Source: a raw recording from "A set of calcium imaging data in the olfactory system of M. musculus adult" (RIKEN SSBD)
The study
In vivo two-photon GCaMP imaging of sensory neuron cell bodies, their axon terminals in glomeruli, and mitral/tufted cells. The collection compares activity during nasal airflow (natural breathing, artificial sniffing or continuous flow) and during odors at several dilutions.

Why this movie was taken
It is one odor trial of many, in a living, tracheotomized mouse. GCaMP3 (brighter when calcium rises) reports mitral/tufted cells, inferred to be dendrites in glomeruli. Odor: acetophenone 1:100 (inferred from the label) for 12 s. Onset at about 55 s is inferred from other trials' signals, so offset would be near 67 s; neither was recorded. Artificial sniffing, one cycle per 0.6 s, is also inferred, with no breathing trace. Both panels show the same 509 x 24 µm strip, 0.66 µm per displayed pixel. Top: fluorescence, fixed contrast. Bottom: dF/F against the 48-53 s mean, blurred 4 µm: black no change, red +30%, yellow +80%, white +150% or more, blue -25%, cyan -50%. Frames are 0.106 s apart, each the mean of 3 scans, covering 48.0-75.9 s of an 81 s recording. Motion and bleaching are uncorrected; detector offset is not subtracted.

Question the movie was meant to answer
Does fluorescence along the strip change around the odor period, where, when and in which direction, and does any change follow the sniff cycle?

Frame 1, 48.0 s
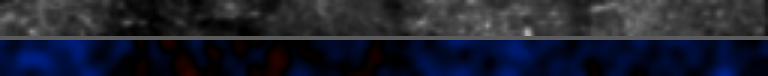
Mitral and tufted cells, the output neurons of the olfactory bulb, are shown here in what are probably their dendrites. Each principal cell normally sends one apical dendrite into a single glomerulus, where its tuft receives glutamate from sensory axons that share one odorant receptor, while periglomerular and short-axon cells inhibit or gate that input. Calcium enters through synaptic receptors and voltage-gated channels during depolarization and spikes, so GCaMP3 brightens with excitation and can dim when ongoing firing is suppressed. Nasal airflow alone can drive this circuit, because sensory neurons respond to mechanical pressure as well as odor. The trial therefore asks what acetophenone adds to any sniff-driven rhythm.

About 7 s before the inferred odor onset, the dendrites are in their pre-odor state. GCaMP3 fills several broad patches of fine-grained neuropil, probably glomerular tufts, separated by dimmer stretches that may be periglomerular borders or poorly labelled tissue. Most bright patches sit modestly below their own 48-53 s mean, so calcium may be at a low point of an airflow-driven fluctuation; one frame cannot separate that from slight tissue motion or drift. The small increases lie mainly in the dim stretches, where low baseline fluorescence magnifies noise, so I would not read them as active dendrites.

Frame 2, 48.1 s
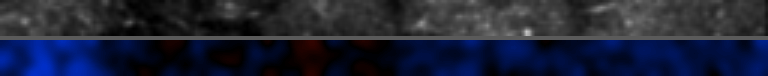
The mitral and tufted dendrites are still in their pre-odor state, and nothing here amounts to a response. The tuft-like patch at one end of the strip has dipped further below its own mean, still by less than about 25%, while the other bright patches stay slightly low and the dim stretch between them still flickers around zero.

A small fall in 0.1 s would fit GCaMP3 releasing calcium after an earlier airflow-driven rise, since this indicator typically decays over a few hundred milliseconds. If so, the end patch may carry a larger sniff-related swing than its neighbours, as expected if glomeruli differ in their mechanical or respiratory drive. However, the fine bright texture also changes between the frames, so a slight shift of the tissue in or out of focus could produce the same dip. Recovery and repetition about every 0.6 s would favour a sniff rhythm, though breathing-related motion could share that period.

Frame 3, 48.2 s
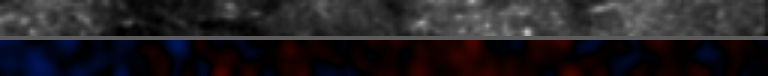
The dendrites have swung back up together: the end patch has recovered most of its dip but remains slightly below its mean, and the other tuft-like patches have moved from just below to just above theirs. This is the recovery that a sniff-driven cycle would need. A puff of air drives many sensory neurons at once, so their glutamate release could depolarize tufts in several glomeruli nearly together, and a small calcium rise within about 0.1 s is plausible for GCaMP3.

The near-simultaneity also fits a less interesting cause. Neighbouring glomeruli usually differ in airflow drive and timing, whereas a small tissue shift affects the whole strip at once, and the fine bright texture changes again here. The end patch could be lagging in phase or simply tilting differently through focus. One upswing does not establish a rhythm, and with odor still about 7 s away it cannot be a response to acetophenone.

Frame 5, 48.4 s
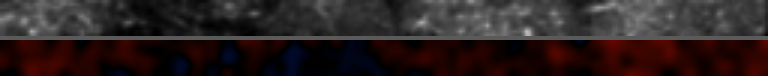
The brighter tuft-like patches have completed an upswing, and calcium in their mitral and tufted dendrites is probably near the top of a pre-odor fluctuation. The end patch climbs quickly from below its mean to modestly above it, then levels off, while the patch at the opposite end keeps a similar small gain. Low to high took roughly 0.2-0.3 s, about half of the inferred 0.6 s sniff cycle.

The dimmer patch in the middle does not join in and drifts slightly below its mean. This uneven pattern modestly favours glomeruli with different airflow drive, or local inhibition holding some tufts back, over a uniform brightness change. Tissue motion is not excluded, because a focus shift affects each patch according to its own structure, and the end patch's jump is fast for GCaMP3. A fall over the next 0.2-0.3 s, with the same patches leading again, would strengthen the sniff reading.

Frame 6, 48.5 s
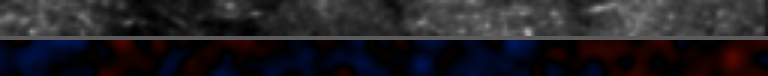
The dendrites' pre-odor upswing has turned into a fall, as a sniff-driven cycle would need. The tuft-like patch beside the darkest stretch drops from about 5% above its mean to just below it within 0.1 s, and the broad patch past the middle also slips slightly under its own. The opposite end patch, near the bright elongated process, weakens but stays just above its mean.

A staggered fall could mean that glomeruli end their airflow-driven input at different phases, or that periglomerular inhibition curtails some tufts sooner. The speed does not rule out calcium decay: in beating heart cells GCaMP3 signals decay over about 0.22-0.25 s (PMC4630588), so a loss of roughly 8% in 0.1 s is possible if ongoing input has already lifted the mean well above the resting level. Parts of the dim stretches drift the opposite way by a percent or so, which is within noise. Tissue motion remains an alternative, and a repeat of the same order in the next cycle is still needed.

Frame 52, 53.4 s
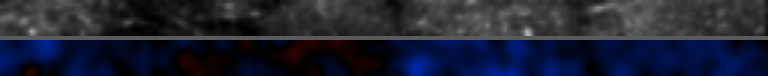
The mitral and tufted dendrites remain in their pre-odor state, but they now show a clear sniff-like rhythm. Since the start they have cycled about every 0.60 s without losing step, the bright tufts swinging roughly 6-9% either side of their means. In the latest cycle they rise from a shared low at 52.9 s, peak near 53.1-53.2 s and are sinking again by 53.4 s. On average the broad patch past the middle peaks first, the end patch beside the darkest stretch about 0.04 s later, and the patch with the elongated process about 0.06 s later. The dim middle patch swings by only about 1.5%, with its small crest 0.1-0.2 s ahead of the broad patch.

Glomeruli with different airflow timing or inhibition would give such lags. The period is the same within a few milliseconds in three other trials of this series, which fits a pump-driven sniff better than the mouse's own tracheal breathing, though small tissue movements paced by the pump could still contribute. The current low is a cycle trough, not suppression by acetophenone.

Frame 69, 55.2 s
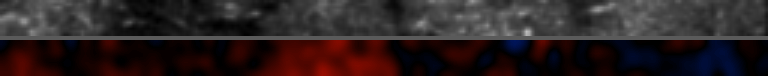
One tuft-like region now breaks from the pre-odor pattern: at 55.2 s, calcium in the dim middle patch probably jumps. Within about 0.1 s, GCaMP3 there goes from near its mean to roughly 10-15% above it, several times its usual swing of 1-2%, across the whole patch and stopping at its dark border with the next one. This confinement fits one glomerulus receiving strong sensory input better than a shift of the whole strip, although local focus changes remain possible.

The other tufts repeat their earlier order. From a shared low at 54.7 s, the broad patch past the middle rises first, the end patch beside the darkest stretch is still high near 55.0 s, and both have waned by 55.1 s, strengthening the sniff reading. The middle patch also tended to crest early, near its neighbours' troughs, so this may be an unusually large peak at its own sniff phase. Its size and timing near the inferred onset make it a candidate first acetophenone response, but one frame cannot decide; persistence or growth over the next sniffs would.

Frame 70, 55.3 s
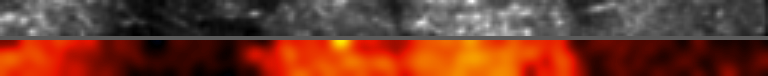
The mitral and tufted dendrites in several glomeruli are now strongly excited, most likely by the first acetophenone-laden sniff. The middle patch, which rose first, climbs further to roughly 40-50% above its mean. The broad patch beside it goes from near zero to about 45-50% within 0.1 s, and the end patch beside the darkest stretch reaches about 30-35%. These rises well exceed the pre-odor swings, while the fine bright texture stays in place and brightens, so calcium entry explains them better than tissue movement.

The patch with the elongated process has gained only about 8%, and the step down at its border is sharp. It may start later, be less sensitive to acetophenone, or be held back by local inhibition; one frame cannot tell. The sequence, middle patch, then broad patch, then end patch, with the patch by the elongated process last, resembles the order of their pre-odor crests. Odor may therefore reach these glomeruli on much the same sniff timing as airflow, with much stronger drive. An ordinary sniff peak alone, raised at 55.2 s, now looks unlikely.

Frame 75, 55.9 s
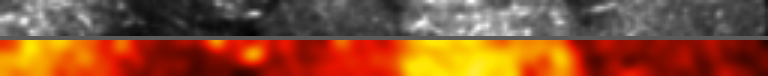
The first odor-driven wave has now recruited every tuft-like patch, and their mitral and tufted dendrites peak in sequence and then start to lose calcium. The middle patch tops out first, near 50% at 55.4 s. The broad patch roughly doubles its gain to about 100% at 55.5 s, and the end patch beside the darkest stretch follows at 55.5-55.6 s, near 75%. The patch with the elongated process also reaches about 40%; it started roughly 0.1 s after the middle patch, so its low signal at first was a delay more than weak sensitivity.

That patch falls by more than half by 55.9 s, whereas the broad patch still holds about 70%. Such different decays suggest brief input or quick inhibition in one glomerulus and prolonged glutamate release or firing in another, since a shared indicator would not explain them. Small structures in the dark stretch rise more slowly, to 55-65% by 55.7 s; the brightest then stays level while the tufts decline. They are possibly processes or cell bodies of tufted cells. One rise and fall fits a single sniff; whether the next adds to this residue is untested.

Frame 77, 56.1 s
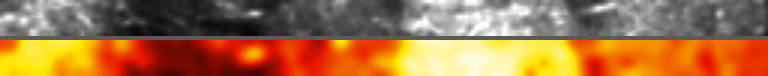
A second odor-driven wave now builds on the first, so the mitral and tufted dendrites are probably receiving another acetophenone-laden sniff. Within 0.2 s the broad patch climbs from about 70% to nearly 120%, beyond its first peak near 100%, because new calcium entry adds to what had not yet cleared. The patch with the elongated process had fallen to roughly 15% and rebounds to nearly 50%, also above its first peak. The end patch gains less, reaching about 80%. The middle patch recovers only from just under 30% to 40-45%, below its first peak near 50%, so its drive has already adapted or is being inhibited.

The waves are about 0.6 s apart, matching the inferred sniff cycle. Much of the dark stretch stays low and its brightest small structure barely changes, which argues against a strip-wide focus shift. The patch with the elongated process, late in the first wave, now rises alongside the others. Residual depolarization or glutamate could explain that earlier recruitment, but 0.1 s sampling cannot settle it.

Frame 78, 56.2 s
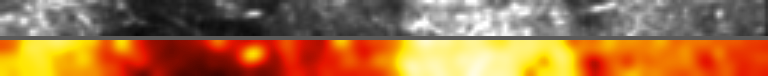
The second odor wave is near its crest, and the mitral and tufted dendrites of different glomeruli are already diverging again. The middle patch gives back part of its gain, slipping from roughly 45% to 35-40% above its mean, while the broad patch holds near 130%, the end patch near 80%, and the patch with the elongated process near 50%. The middle patch also peaked first in the previous wave, so its early turn probably reflects earlier or briefer sensory input, or inhibition that catches up sooner. The loss is small, however, and needs to continue.

The brightest small structure in the dark stretch, nearly flat during the rise, now climbs modestly while its surroundings stay low. It also lagged the tufts in the first wave, which would suit a cell body or process that fills with calcium after the tufts are driven, though its identity is unknown and a slight focus shift could affect so small an object.

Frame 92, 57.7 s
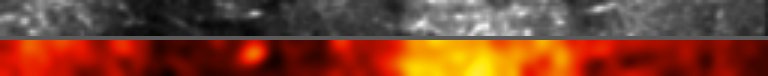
The mitral and tufted dendrites have settled into a sniff-locked odor response that is no longer building. A third wave at 56.7 s only matched the second, and at the latest crest, about 57.2-57.3 s, the broad patch reaches roughly 110% above its mean, the end patch 60%, the patch with the elongated process 45% and the middle patch 35%. That crest falls about two 0.6 s cycles after the second, supporting the sniff rhythm. By 57.7 s the broad patch still holds 60-65%, while the patch with the elongated process has dropped to about 15%.

The early summation therefore did not continue, and the end patch has lost the most, about a fifth of its second crest. Sensory adaptation, depression of the axon terminals or presynaptic inhibition by periglomerular cells could all trim later waves; bleaching is unlikely over a second. The brightest small structure in the dark stretch falls by about a quarter between crest and trough as the end patch drops by half, which would suit slower calcium clearance, perhaps in a cell body.

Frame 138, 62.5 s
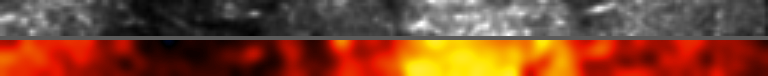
Between 57.7 s and 62.5 s, the mitral and tufted dendrites keep answering the odor sniff by sniff, but they adapt unequally. The latest cycle crests near 62.1 s, falls to a low at 62.4 s and is already climbing again. The broad patch swings from roughly 95% down to 50%, so it never clears its calcium between sniffs, probably because strong input and overlapping GCaMP3 decays sustain a plateau. The end patch instead drops from about 40% to 10%, and the patch with the elongated process from nearly 40% to 10%.

Compared with the 57.2 s crest, the end patch has lost about a third and the broad patch, the middle patch and the patch with the elongated process each about 10-15%. The brightest small structure in the dark stretch has faded by about half. Bleaching alone would not spare some tufts so well, and in other mice glutamate input to mitral and tufted dendrites adapts differently from glomerulus to glomerulus (PMC8059884), so glomerulus-specific input adaptation or inhibition is likelier. That small structure now falls and recovers with the tufts, weakening the slow-clearance reading. Because its surroundings also dip slightly at 62.4 s, some of this swing may be motion.

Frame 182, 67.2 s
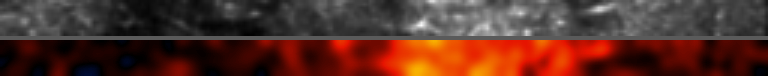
Twelve seconds into the inferred odor period, acetophenone is still driving the mitral and tufted dendrites sniff by sniff, the twentieth such wave since 55.4 s. This wave starts from a low at 66.7 s and crests near 66.9 s. The broad patch reaches about 90% above its mean and the patch with the elongated process about 35%, both close to the 62.1 s crest. The end patch beside the darkest stretch, at 35%, has slipped a little further, whereas the middle patch has crept up from about 30% to 36%. Input and inhibition have therefore probably reached a near balance in most tufts, with a slow recovery in one, and bleaching has cost little.

By 67.2 s the end patch is back near its mean and the broad patch holds only about 40-45%, slightly lower than at 66.7 s. This deeper trough falls near the inferred odor offset but still fits the sniff cycle; a weak or missing next wave would show that odor has ended. The elongated process keeps about 30% while the neuropil beside it nearly empties, suggesting stronger input or slower calcium clearance, as in a thick dendrite or cell body.

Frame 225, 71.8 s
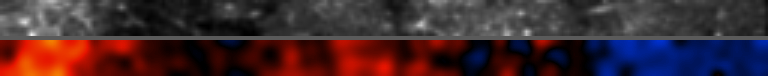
Acetophenone's drive has ended, leaving the mitral and tufted dendrites of different glomeruli in different states. After the 66.9 s crest the broad patch makes no further wave at 67.5 s; its calcium plateau drains to the pre-odor mean by 67.7 s and then swings only about 10% either side of it. The neuropil beside the elongated process passes below its mean at 67.4 s and sits 14-18% under it until about 71 s, with its sniff rhythm cut to roughly a quarter of its pre-odor size; by 71.8 s the swings are returning. Loss of airflow drive to sensory neurons left depressed by odor would explain both the lower level and the missing rhythm, though inhibition could too.

The end patch beside the darkest stretch keeps a large rhythm, from near its mean at 71.4 s to about 40% at 71.7 s, far above its pre-odor swings. The middle patch first empties, then starts a new rhythm that crests near 28% at 69.9 s and is now shrinking. Lingering odorant, prolonged firing or release from inhibition could sustain these; in awake mice, post-odor activity in glomeruli often runs opposite to the odor response (PMC13066794). Three other trials repeat the whole pattern at odor offset, so slow focus drift is unlikely to be its main cause.

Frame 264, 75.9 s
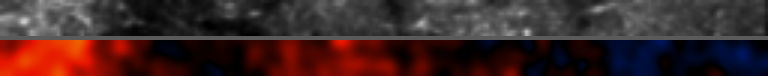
About nine seconds after the inferred odor offset, the mitral and tufted dendrites share a sniff-paced rhythm but have not returned to their pre-odor state. The end patch beside the darkest stretch falls from about 30% above its mean at 75.3-75.4 s to near it at 75.7 s, then regains about 30% by 75.9 s. Its swing has hardly changed since odor ended and is still nearly twice its pre-odor size, so whatever sustains it is not fading quickly, whether lingering odorant, prolonged sensory drive or a lasting change in gain.

The neuropil beside the elongated process swings from about 15% below its mean to just under it; both its level and its rhythm have partly recovered since 71 s, as expected if airflow drive is returning to a depressed input. The broad patch goes from about 10% below to just above its mean. The middle patch, whose rhythm has roughly halved since 70 s, now shares their trough. This synchrony fits common airflow drive, though pump-paced tissue motion could add to it. The same late pattern appears in three other trials, which favours a physiological aftereffect over focus drift; whether the lowered neuropil is inhibited or simply receives less input is not shown.

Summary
Mitral and tufted cells receive glutamate from sensory axons in glomeruli, while local interneurons shape how strongly and when they respond. GCaMP3 reports the resulting calcium in what are probably their dendritic tufts. Before odor, the bright tufts cycled every 0.60 s by 6-9% at slightly different phases, probably with airflow. At 55.2-55.3 s strong excitation began, first in the middle patch, and by 55.6 s every tuft had joined. A second wave at 56.1 s added to the first, lifting the broad patch to nearly 120% above its mean. The tufts then answered sniff by sniff, twenty waves in all, with unequal adaptation: the end patch's crests fell by more than half, the broad patch's by about a fifth. The broad patch held a plateau between sniffs, whereas the end patch and the one with the elongated process nearly emptied. No odor-sized wave followed the crest at 66.9 s, and the broad patch reached its pre-odor mean by 67.7 s. Afterwards the glomeruli diverged: the end patch kept an enlarged rhythm, the middle patch regained one that slowly faded, and neuropil beside the elongated process fell 14-18% below its mean, nearly lost its rhythm, and partly recovered from about 71 s.

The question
The movie answers most of this. Fluorescence rises around the inferred odor period, from 55.2-55.3 s to about 67.4 s, in all tuft-like patches and most strongly in the broad one. The roughly 12 s duration matches the inferred odor pulse. The waves keep a 0.60 s period before, during and after odor, matching the inferred sniff. After odor, directions differ: the end patch stays raised and the neuropil beside the elongated process lowered (75.9 s). Three other trials of the same odor show the same rises, adaptation and late divergence, so slow drift is unlikely to explain them. Without breathing or valve traces, or a no-odor trial, sniff locking and odor causation remain inferred, and pump-paced motion could add a little to the rhythm.

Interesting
1. Odor largely preserved the order of activation. The middle patch led the first odor wave, followed by the broad patch about 0.06 s later, the end patch and then the patch with the elongated process. Their pre-odor crests followed the same order, although the middle patch's was tiny. Airflow and odor may therefore reach each glomerulus on the same sniff timing. Confidence is moderate, given 0.1 s sampling; the order repeats in three other trials, and faster imaging with recorded airflow and several dilutions would test it.

2. Rhythm after odor depended on the glomerulus. It stayed large in the end patch, came back in the middle patch after about a second and faded over several more, and was nearly lost beside the elongated process for about three seconds. Lingering odorant or release from inhibition could sustain it in the first two; depressed airflow input could explain the loss in the third. In other mice, suppressed calcium in these dendrites usually came with suppressed glutamate input (PMC8059884). The pattern is clear, its cause uncertain; imaging axon terminals or glutamate simultaneously and blocking inhibition would help.

3. Glomeruli cleared calcium differently between sniffs and adapted differently over the pulse. The broad patch held a plateau and adapted little, whereas the end patch nearly emptied and lost more than half its crest. This could reflect prolonged input or weaker inhibition. I am fairly confident of the difference, less of its cause; varying sniff rate and pairing glutamate with calcium imaging would separate input from clearance.

